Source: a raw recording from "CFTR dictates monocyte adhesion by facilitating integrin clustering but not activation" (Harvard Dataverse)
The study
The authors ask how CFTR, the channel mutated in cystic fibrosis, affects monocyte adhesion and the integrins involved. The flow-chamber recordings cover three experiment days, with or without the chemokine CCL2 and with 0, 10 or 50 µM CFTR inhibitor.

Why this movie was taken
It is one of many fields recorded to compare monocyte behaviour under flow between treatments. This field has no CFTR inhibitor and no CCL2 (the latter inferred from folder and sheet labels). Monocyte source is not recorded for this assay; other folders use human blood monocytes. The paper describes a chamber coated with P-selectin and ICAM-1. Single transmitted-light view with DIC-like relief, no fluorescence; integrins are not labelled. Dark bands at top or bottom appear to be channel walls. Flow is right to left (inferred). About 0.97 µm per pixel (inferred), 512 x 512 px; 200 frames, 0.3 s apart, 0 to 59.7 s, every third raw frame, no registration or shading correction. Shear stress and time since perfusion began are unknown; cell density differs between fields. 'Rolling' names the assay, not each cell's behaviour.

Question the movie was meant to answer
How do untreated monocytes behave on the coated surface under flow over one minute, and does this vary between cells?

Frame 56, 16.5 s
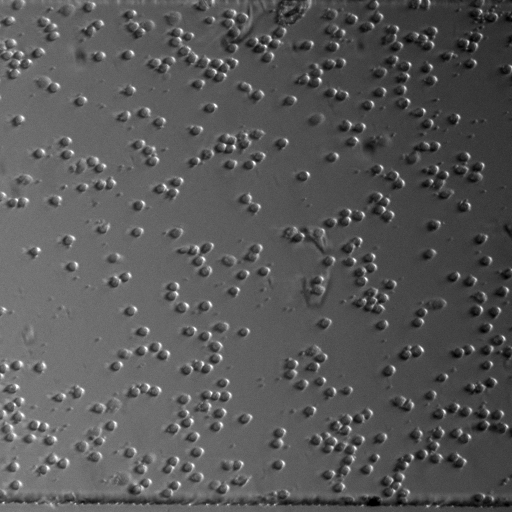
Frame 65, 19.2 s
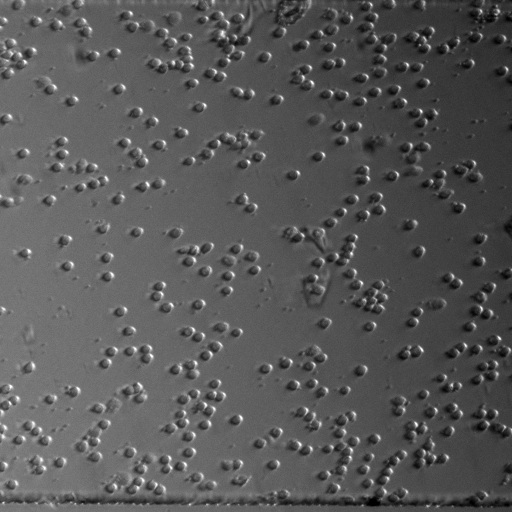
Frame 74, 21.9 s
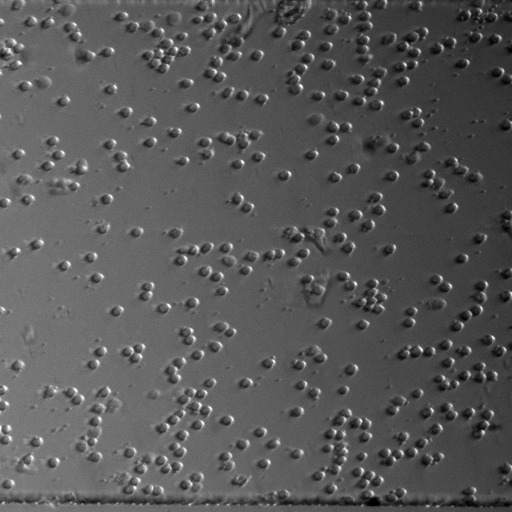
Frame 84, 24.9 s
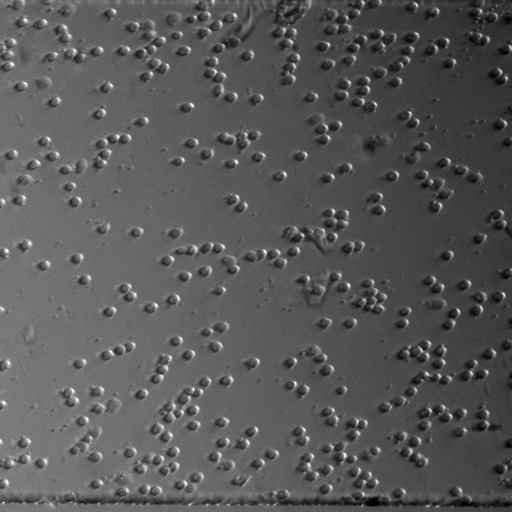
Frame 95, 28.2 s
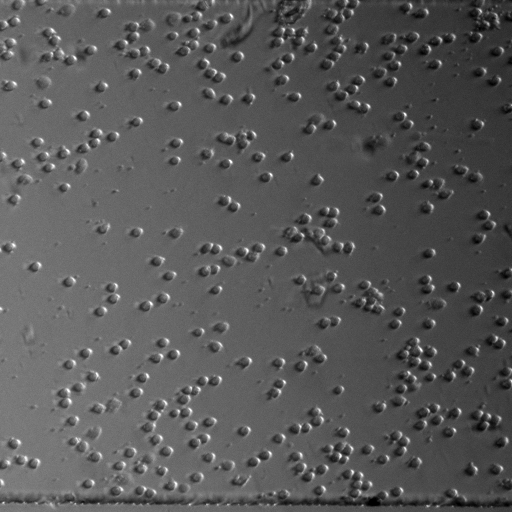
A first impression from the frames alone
Two monocytes cross the same strip in turn at about twofold different speeds and with different outcomes. Seen: the first cell covers about 44 µm in about 12 s (16.5–28.8 s, roughly 3.6 µm/s), touches the held cell and is gone from there by 30.6 s. A second follows at nearly the same level, covers about 47 µm in about 25 s (34.5–59.7 s, roughly 1.9 µm/s), and is still in contact at the end. Distances are eye measurements. Because coating position and nominal shear are shared, this is a natural paired comparison. Inference: it favours cell-intrinsic differences in PSGL-1, microvilli or basal integrin state over patchy coating. Changed flow, cluster shielding or ligand removed by the first cell remain possible.

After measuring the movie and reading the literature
Two monocytes, one path, ordinary speed differences
Two monocytes rolled one after the other along the same path at different speeds (about 3.3 and 2.1 micrometres per second where the path was clear), but 25% of 104 such pairs in this movie differed at least as much, and their apparently different fates cannot be compared because the movie ends while the second cell is still in contact.

The question is whether two monocytes that use the same path in turn show that rolling speed belongs to the cell and not to the coating. Two limits come first: in this movie the cell-versus-place test is not resolved, and the proposed causes (PSGL-1, microvilli, integrin state) cannot be seen in unlabelled images.

The event itself is real. Cell A crosses from the cluster to a long-held round cell, touches it and disappears; cell B later follows at the same level, more slowly, and is still touching when the recording stops. The reader's speeds are reproduced for their intervals. Position-matching weakens them: 3.32 and 2.10 um/s along the clear 38 um, but 2.06 and 1.97 um/s just upstream. A was then touching another cell and sped up once it left; B also had a neighbour for much of the movie, yet kept about 2 um/s when alone. A's speed is therefore not a constant of A, and the pair shares less than supposed. Nor do the outcomes compare: A left after 2.4-3 s, B was cut off at 4.2 s, and 140 contacts with held cells last a median of 3.3 s.

Among 104 sequential same-strip pairs, the median ratio is 1.31 and 25% reach 1.58, so this pair is ordinary. One cell at two places 60-80 px apart correlates at 0.37 (0.24 to 0.48); two cells at one place at 0.17 (-0.08 to 0.38). The order is the same in 5 of 5 movies, but the intervals separate in only 1 of 5, an inhibitor-treated field. Persistence weakens by 100 px, and the main movie's same-strip pairs agree slightly better than different-strip pairs (1.39 v 1.48), which leaves room for a place effect. Flow was steady by population speed, though not checked with beads. The 0.3 s sampling and the tracker's link limit hide or cut fast jumps.

Speed variation in cells rolling on P-selectin is published; PMC5349612 traces much of it to patchy adhesion on the cell surface. The source paper could not be opened; its abstract does not discuss this. Nothing new is claimed.

One unvalidated lead: rollers touching held cells are lost 2.3-4.1 times more often per second than free rollers, with intervals excluding 1 in 4 of 5 movies. An unblinded audit in one movie found only about half of the losses to be true disappearances, and contact with moving cells also raises loss. It needs the full-rate recordings and blinded scoring.

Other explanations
1. Patchy coating. Same-place correlation spans zero in 5 of 5 movies, and A and B differ at one place. But its upper limit in the main movie is 0.38, overlapping the same-cell interval, so it is not excluded; A may also have changed the surface before B. About 15% as the main cause of this pair's difference.

2. Company and cluster shielding. It fits A (slow with its partner beside the cluster, faster afterwards). Against: B stays slow when alone; within tracks free/contact speed ratio is 1.13 (n 16, p 0.63, main), 0.87 (n 8, p 0.11, field 6), 0.95 (n 8, p 0.55, NA CFTR 50 uM field 4). These samples are too small to exclude a modest effect. About 15%.

3. Flow change. Population speed is flat and distant cells at the same time correlate at 0.00 (-0.02 to 0.02) in main. In field 2 there is a weak common component, 0.05 (0.01 to 0.10). No beads or free cells were measured. Under 5%.

4. Different outcomes as a real cell difference. B is censored at 4.2 s. In 140 contacts with held cells the median is 3.3 s (10th-90th percentile 0.9-7.8 s), with track losses counted as endings, so neither value is unusual. A cell released from the cluster at frames 99-100 may have disturbed A; not tested.

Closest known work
Nearest: PMC5349612 (passages opened). Same: single HL-60 cells rolling on P-selectin vary in speed under constant shear; much of it is attributed to patchy adhesion on the cell's own surface, and PSGL-1-coated beads roll far more uniformly. Different: a cell line, rotation tracking, no sequential pairs. Left as new here: only a cell-versus-place comparison in primary-assay monocyte movies, resolved in 1 of 5, so no new claim is made.

PMC5663538 (passages opened). Same: single-cell instantaneous and average velocities on P-selectin. Different: compares cell types and shear, not cells sharing a path.

PMC13685610 (passages opened). Later related study of integrin clustering; the passages seen do not address this.

PMC1839892, PMC2824748 (not opened; abstracts). Simulations of individual leukocyte rolling and adhesion.

Searches on collisions of rolling with adherent cells gave no direct match.

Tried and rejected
- Common flow change: not supported.
- Drift or brightness artefact: rejected.
- Contact with a partner as a general brake: no within-track effect found, samples of 8-16 tracks.
- Replaying the held-cell site in field 6, which shows the same debris marks shifted by about -18, +2 to +4 px and a held cell at the matching place: one tracked contact, lost after 0.6 s in a crowd. Uninformative.
- A check gave no output; a check stopped at CCL2 field 1 with an indexing error, so Adherence field 9 was not analysed.
- The 5.5 px link limit breaks tracks at large forward jumps. This probably underestimates speed spread, may inflate same-cell correlation and inflates 'vanished' counts.
- Same-cell correlation at 160 px in main was -0.74, but on 6 pairs.

